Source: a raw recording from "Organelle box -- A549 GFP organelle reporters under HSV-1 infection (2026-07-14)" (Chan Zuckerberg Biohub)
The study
Live A549 human lung adenocarcinoma cells, each well carrying one GFP-tagged organelle marker, are left uninfected or infected with mCherry-tagged herpes simplex virus 1 (HSV-1) at MOI 3 and imaged every 3 h on a spinning-disk confocal.

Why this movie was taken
It is one of 18 uninfected control fields (wells A2, B2) for this marker, alongside 32 infected fields; it is from well B2 and was not chosen for what it shows. Top left: GFP, labelled EDC4 (P-bodies), but the name is doubtful; the pattern matches ATG101 (autophagosome formation sites) on other plates, so lines may have been swapped. Top right: label-free phase, one plane. Bottom left: viral mCherry, which fills infected cells, one plane. Bottom right: Hoechst (DNA), one plane. Seven frames, at 0, 3, 6, 9, 12, 15 and 18 h after virus was added to the infected wells; 0.351 µm per pixel. GFP is a maximum projection that may not span the whole cell depth. Fluorescence is reduced in size, with gamma 0.7 and fixed contrast; the brightest parts can saturate. Bleaching, drift and focus are uncorrected. Cells can move, divide or detach unseen between frames.

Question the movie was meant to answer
Without virus, how do the GFP marker's pattern, the cells and their nuclei look over 18 h, and do they change?

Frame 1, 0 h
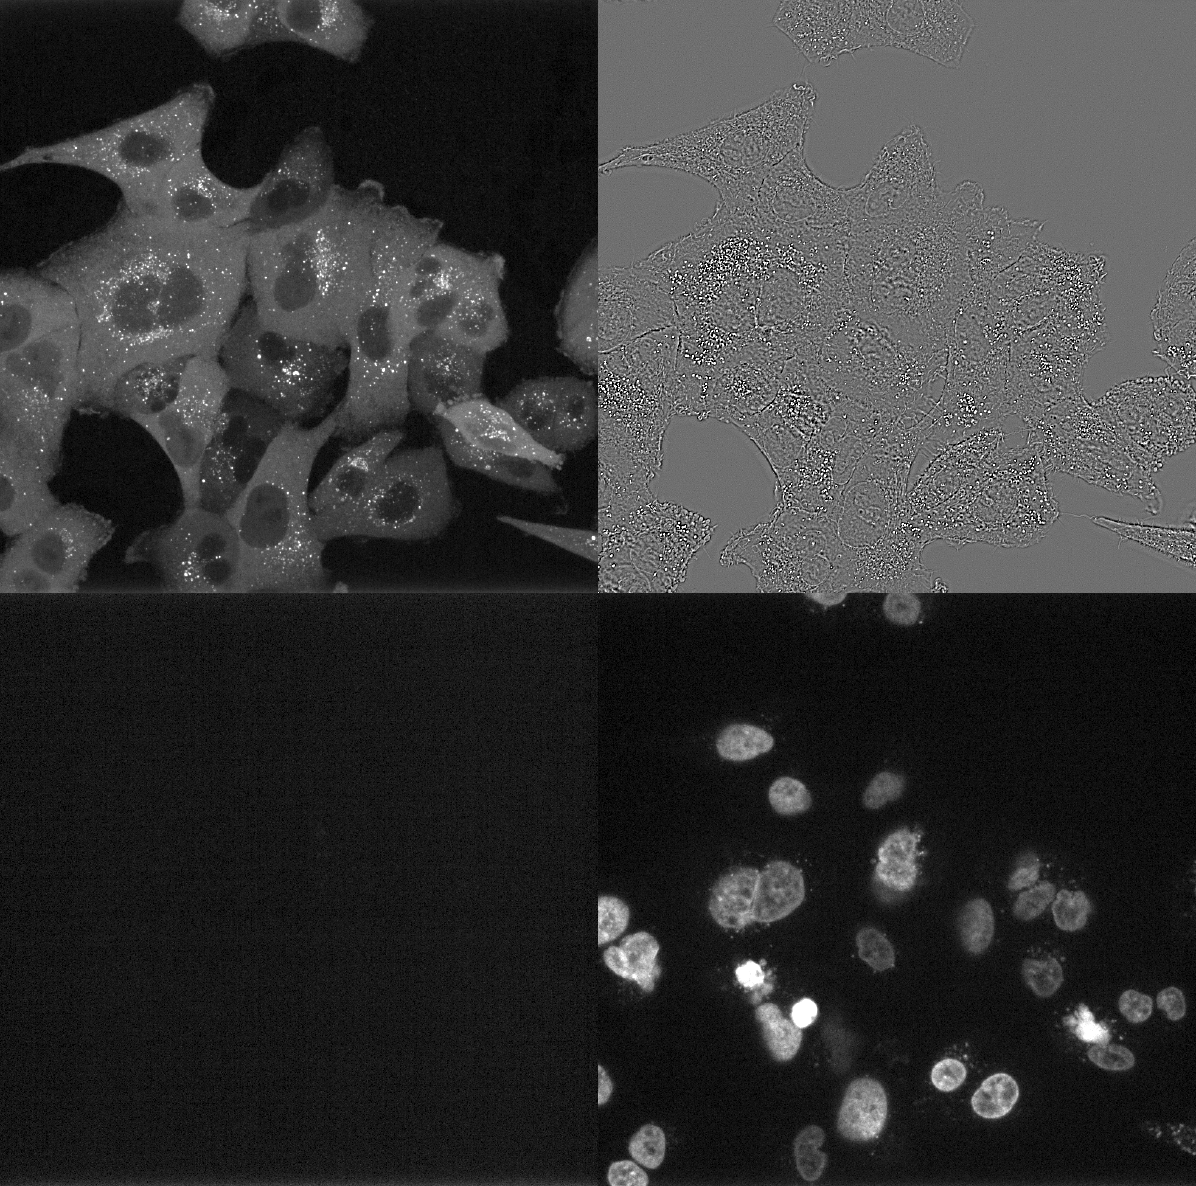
These are A549 lung carcinoma cells, an epithelial-derived line growing as a spread island with free edges. The GFP-tagged protein exists in two pools, a diffuse one in the cytoplasm, largely excluded from nuclei, and bright puncta. If it is EDC4, the puncta are P-bodies, condensates where EDC4 scaffolds the mRNA-decapping machinery. If it is ATG101, they are sites where the ULK1 complex gathers to start autophagosomes. The many small puncta crowded beside nuclei perhaps favour the latter, but cannot settle it. In infected wells, HSV-1 could disturb either process, since it degrades host mRNA and can block autophagy; this field gives the baseline.

The cells are uninfected, with no mCherry above background, and most are well attached, with thin, ruffled margins at the island's edge. Diffuse GFP and puncta number differ between neighbours, so expression or activity is already heterogeneous. One large cell appears to hold two nuclei in shared cytoplasm, probably from failed cytokinesis or fusion. Most nuclei are oval with textured interphase chromatin, but three bodies are intensely Hoechst-bright. One is round and compact, which suggests condensed DNA from a dead cell. The other two are lobed nuclei in attached, puncta-rich cells, one of them a compact, GFP-bright cell lying against its neighbour, so bright Hoechst alone does not show that these cells are dying. Tiny Hoechst specks around several nuclei may be dye in lysosomes, or extranuclear DNA.

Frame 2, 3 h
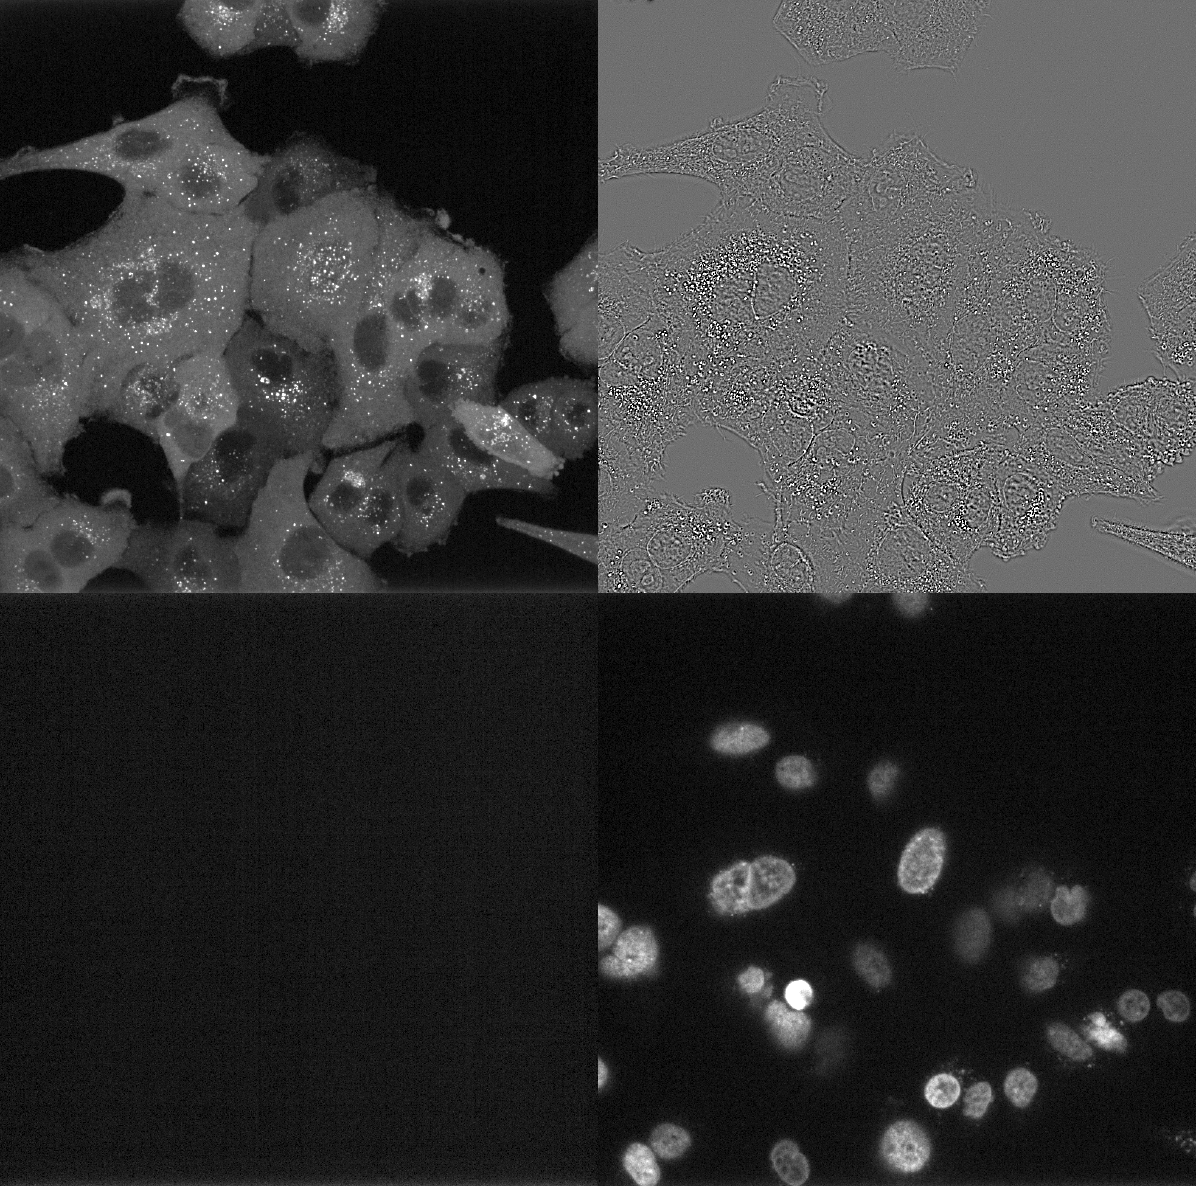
The uninfected population is both dividing and spreading. In the lower right of the island, one large nucleus of about 200 µm² has been replaced by two of about 100 and 117 µm², each in its own cell outline, while the neighbouring nucleus keeps its size. A cell has therefore almost certainly divided within 3 h, although mitosis itself was not caught. Both daughters carry puncta, so any mitotic loss of puncta would have to be reversed within that time.

Edge cells push out new ruffled lamellipodia, probably by actin assembly, and spreading cells narrow the gap in the lower part of the island, from about 1,600 to 1,000 µm². No viral mCherry appears.

The GFP puncta also change position. In the large binucleate cell they now lie more widely through the cytoplasm, and in its neighbour a one-sided cluster becomes a ring around and over the nucleus, whose lobed outline now looks smooth. Transport or fresh assembly could explain this, as could projection depth, and neither identifies the marker.

The GFP-bright compact cell remains attached and keeps its puncta. Its Hoechst signal and that of the other lobed bright nucleus have dimmed, perhaps through focus, while the round body stays compact.

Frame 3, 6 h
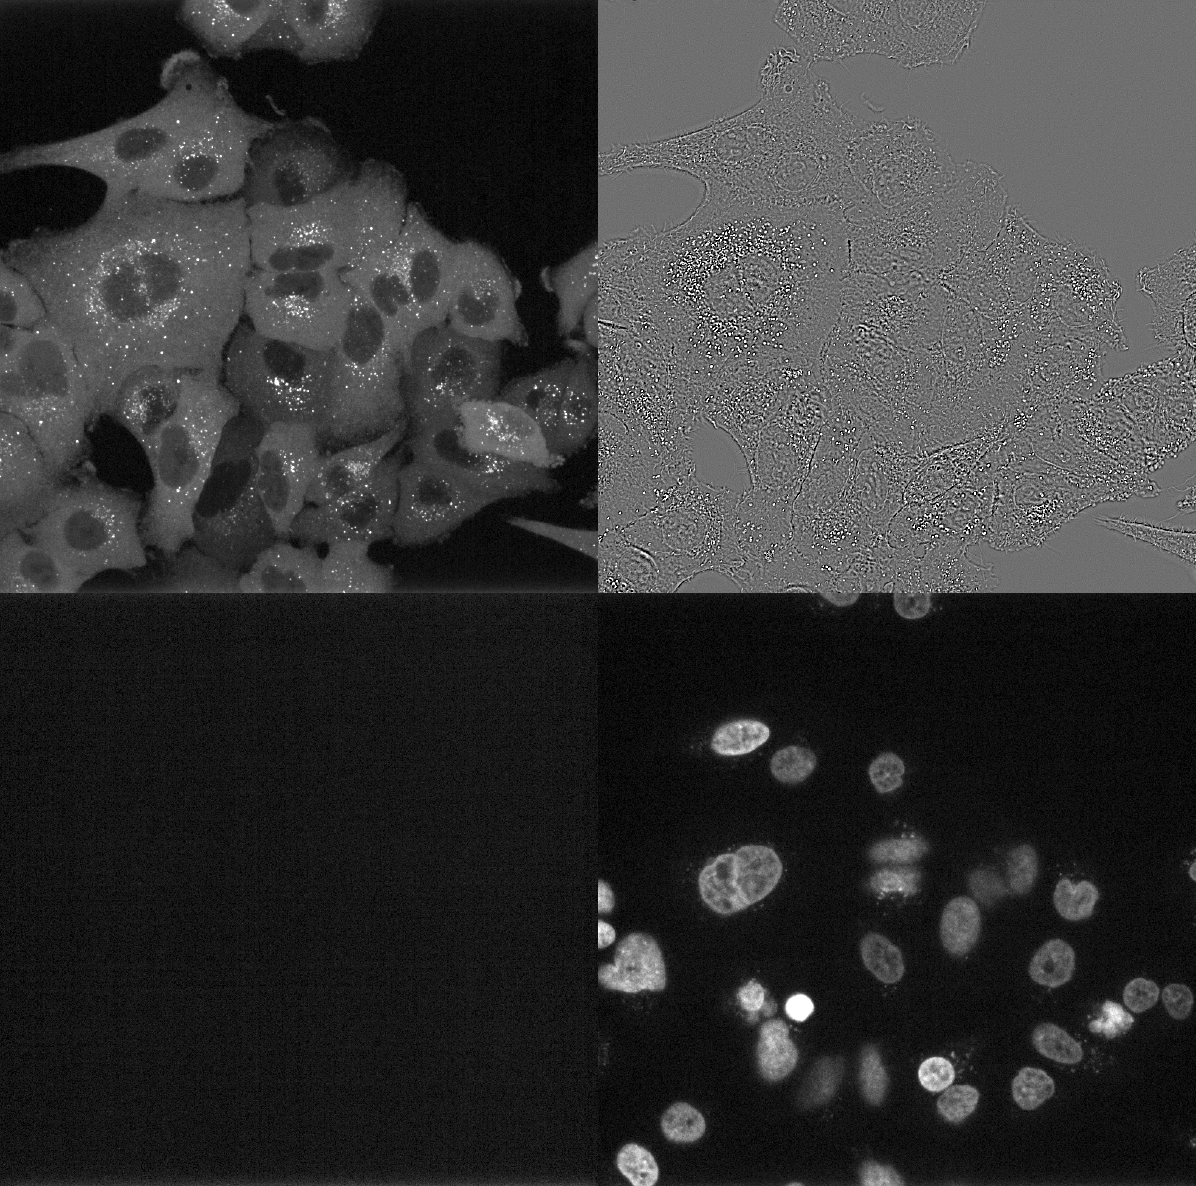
Two more uninfected cells have almost certainly divided. The neighbour of the large binucleate cell had a single nucleus of about 290 µm², now replaced by two of about 118 and 103 µm², flattened and lying parallel, each with interphase-like Hoechst signal, so mitosis and nuclear reassembly fit within 3 h. Lower in the island, a broad cell with a large bright nucleus is replaced by two cells of matching GFP level with smaller nuclei, one partly outside the field, which probably makes a second pair.

Both daughters beside the binucleate cell carry GFP puncta, clustered on their outward-facing sides, where Hoechst specks also collect. Organelles probably gather there around each centrosome, though whether the puncta were inherited or reassembled was not seen. The ring and smooth nucleus at 3 h may therefore have been a pre-mitotic state.

In the binucleate cell the puncta move partly back toward the nuclei, so the wider scatter at 3 h did not progress. Cells bordering the lower gap spread and narrow it further.

The GFP-bright cell remains attached and has broadened, with a lobed, bright nucleus. The round Hoechst body stays condensed, probably a pyknotic remnant. Viral mCherry remains absent, so this turnover is normal for proliferating cells.

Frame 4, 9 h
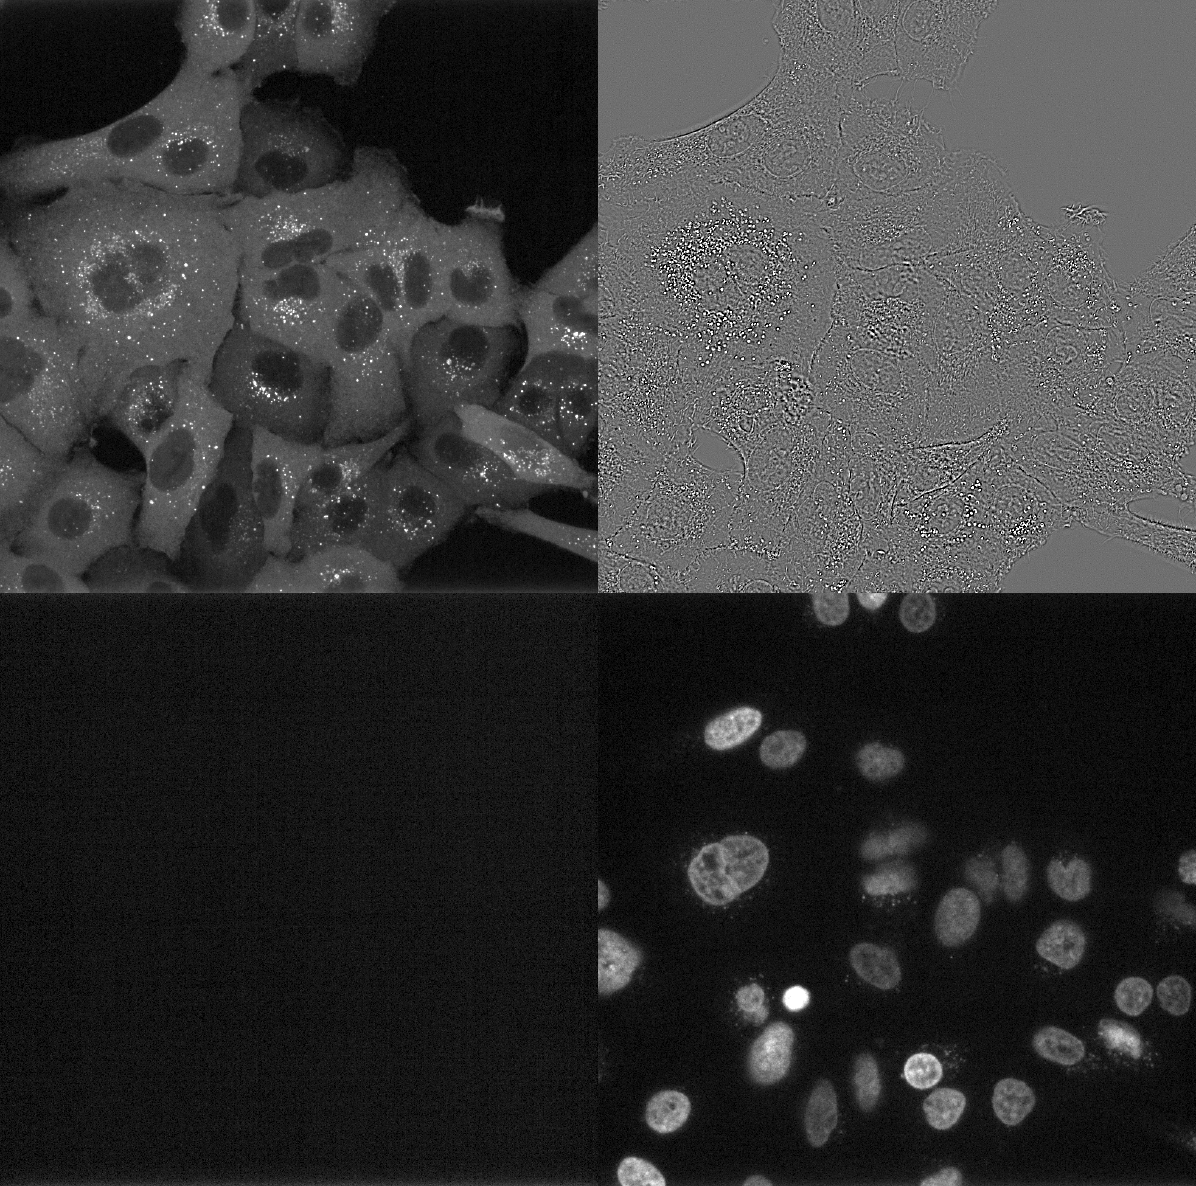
The uninfected cells are joining into a more continuous epithelial sheet, probably by lamellipodial crawling followed by new cell-cell adhesion. The separate group above moves toward the island and now touches it, and the group at the right edge also makes contact. The lower gap shrinks again, to about 200 µm².

The GFP-bright cell stretches into a spindle against its neighbours, keeps its puncta, and its lobed nucleus becomes smoother and elongated, so it is a living cell changing shape. The round Hoechst body, by contrast, stays compact beside a granular clump in phase, which fits a dead-cell remnant.

The two daughters keep parallel nuclei and outward-facing puncta, so this polarity has outlasted mitotic exit by hours. In a dim cell near the right edge, scattered puncta gather against one side of the nucleus; microtubule transport or new assembly could do this, and either marker remains possible. No mitosis or viral mCherry is visible.

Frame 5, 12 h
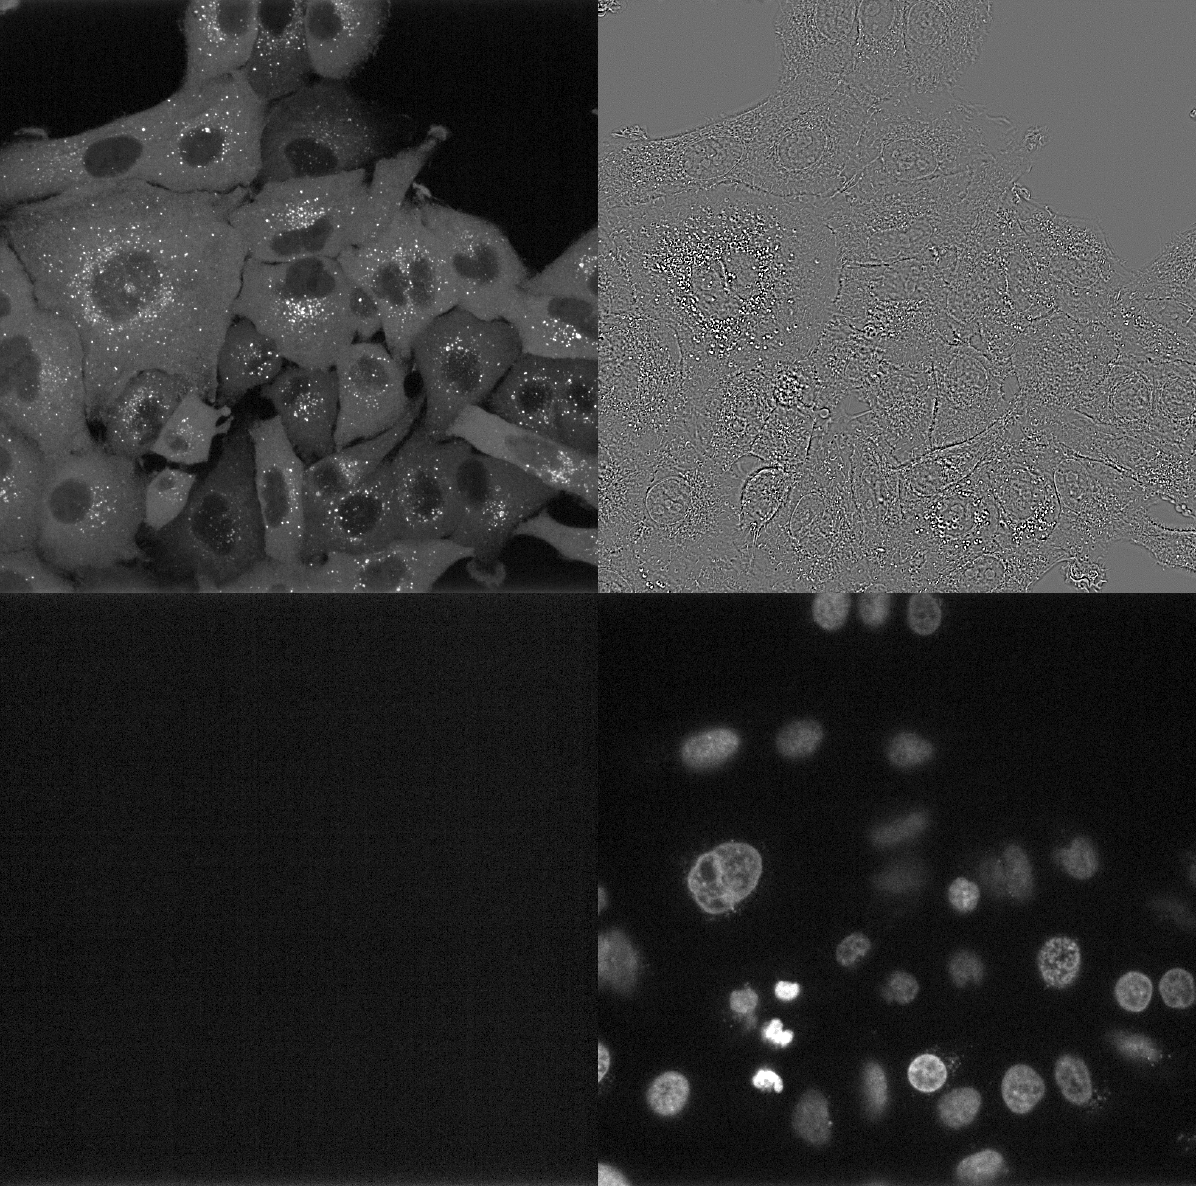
Three cells in the middle and lower island have divided within this 3 h interval, so the uninfected population is actively cycling. Below the dead-cell remnant, one nucleus of about 150 µm² is replaced by two small, lobed, intensely Hoechst-bright masses of under 60 µm², each in its own compact, GFP-bright cell. Such a matched pair fits telophase or very early G1, before chromatin decondenses and the daughters respread; apoptotic fragmentation is less likely. The other two pairs, one dim and one brighter in GFP, already have less condensed, interphase-like nuclei of about 85–105 µm², so they probably divided earlier. Small new gaps beside the daughters suggest that mitotic rounding pulled on neighbouring contacts.

Puncta are present in all three pairs. Even in the newest, one daughter has a clear cluster beside its still condensed nucleus and the other has fewer, so puncta either survive mitosis in part or return very early. They stand out less from its bright diffuse pool than in the dim pair, where they hold a much larger share of the GFP. Neither P-bodies nor autophagosome sites can be excluded, since no cell was caught in mitosis. A dim cell nearby now has coarsely granular chromatin, possibly early prophase.

The 6 h daughters keep outward-facing puncta. Their fainter Hoechst is probably focus. Viral mCherry remains absent.

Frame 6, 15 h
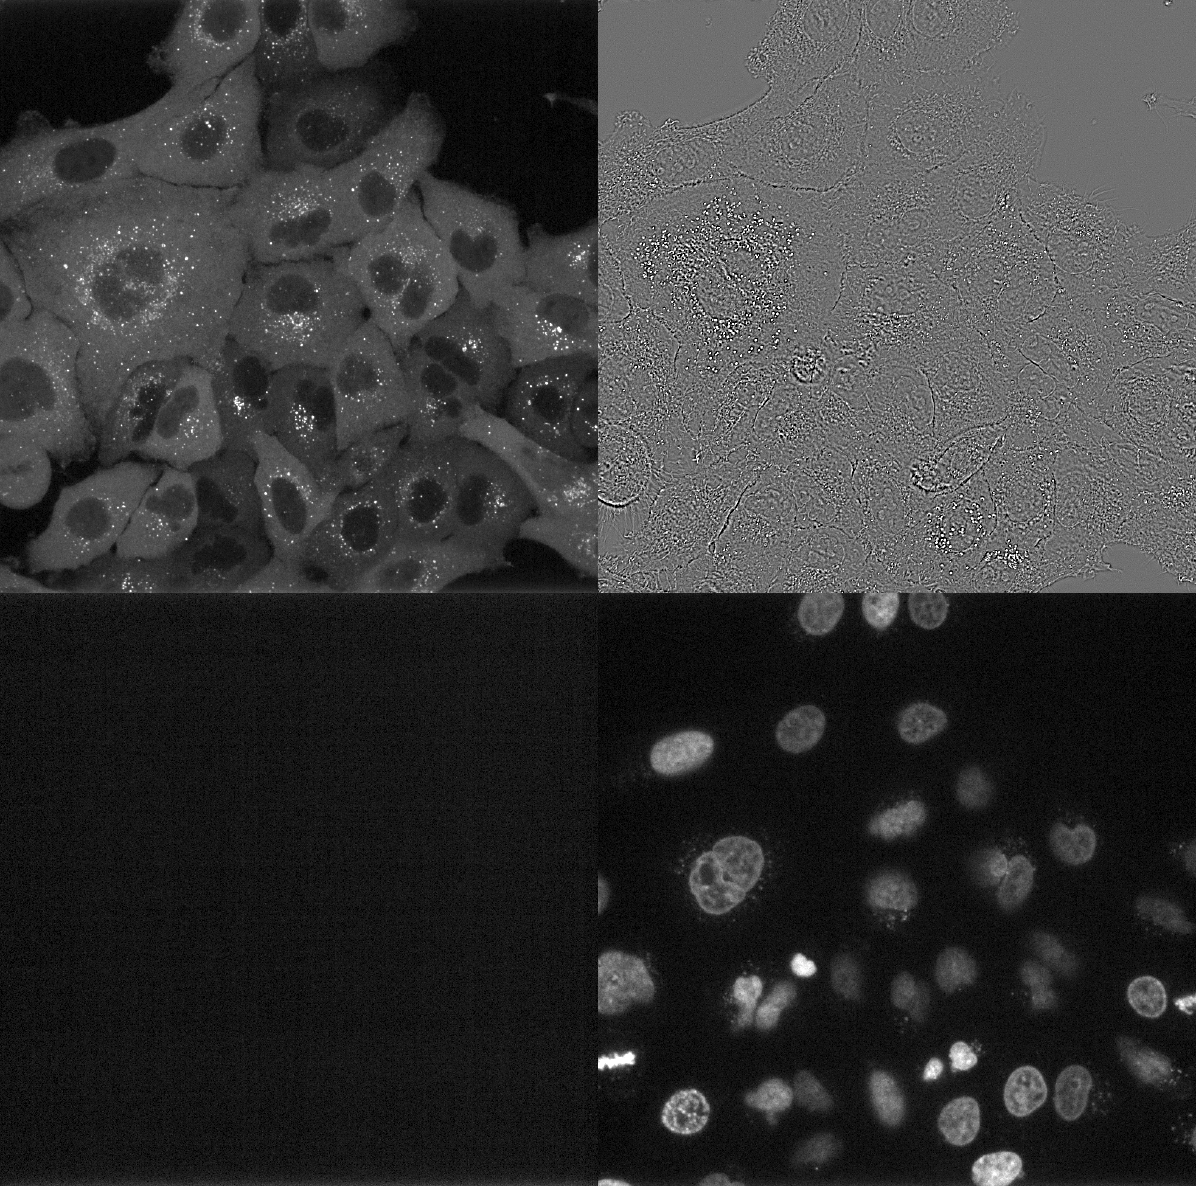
Two cells are now caught in mitosis. At the left edge the chromatin forms a dense, narrow bar, a metaphase plate seen side-on, inside a rounded body pulling away from its neighbours, and its GFP is almost wholly diffuse. At the right edge, one of two sister-like dim cells has condensed, clumped chromosomes, yet bright puncta still lie beside them and hold about as much of its GFP as before. Mitosis therefore does not clear the puncta in every cell, although this one is cut by the field edge. In U2OS cells P-bodies, including the EDC4 (Hedls) antigen, disperse in mitosis (PMC3534667), and autophagosome synthesis is reported to be repressed (PMC7138195), though another study finds mitotic autophagy promoted (PMC7282624). The marker remains unresolved.

The bright pair from 12 h has respread, with larger, decondensed nuclei and visible puncta, confirming telophase or early G1. The dim cell with granular chromatin now has two nuclei, supporting prophase. Similar coarse chromatin in a lower-left cell may mark the next entry.

In the lower island, one round nucleus is replaced by two small, Hoechst-bright bodies in a retracted, spindle-shaped cell that stays attached. Late division is likelier, although their unequal size in one plane leaves apoptosis possible. The pyknotic remnant persists. Viral mCherry remains absent.

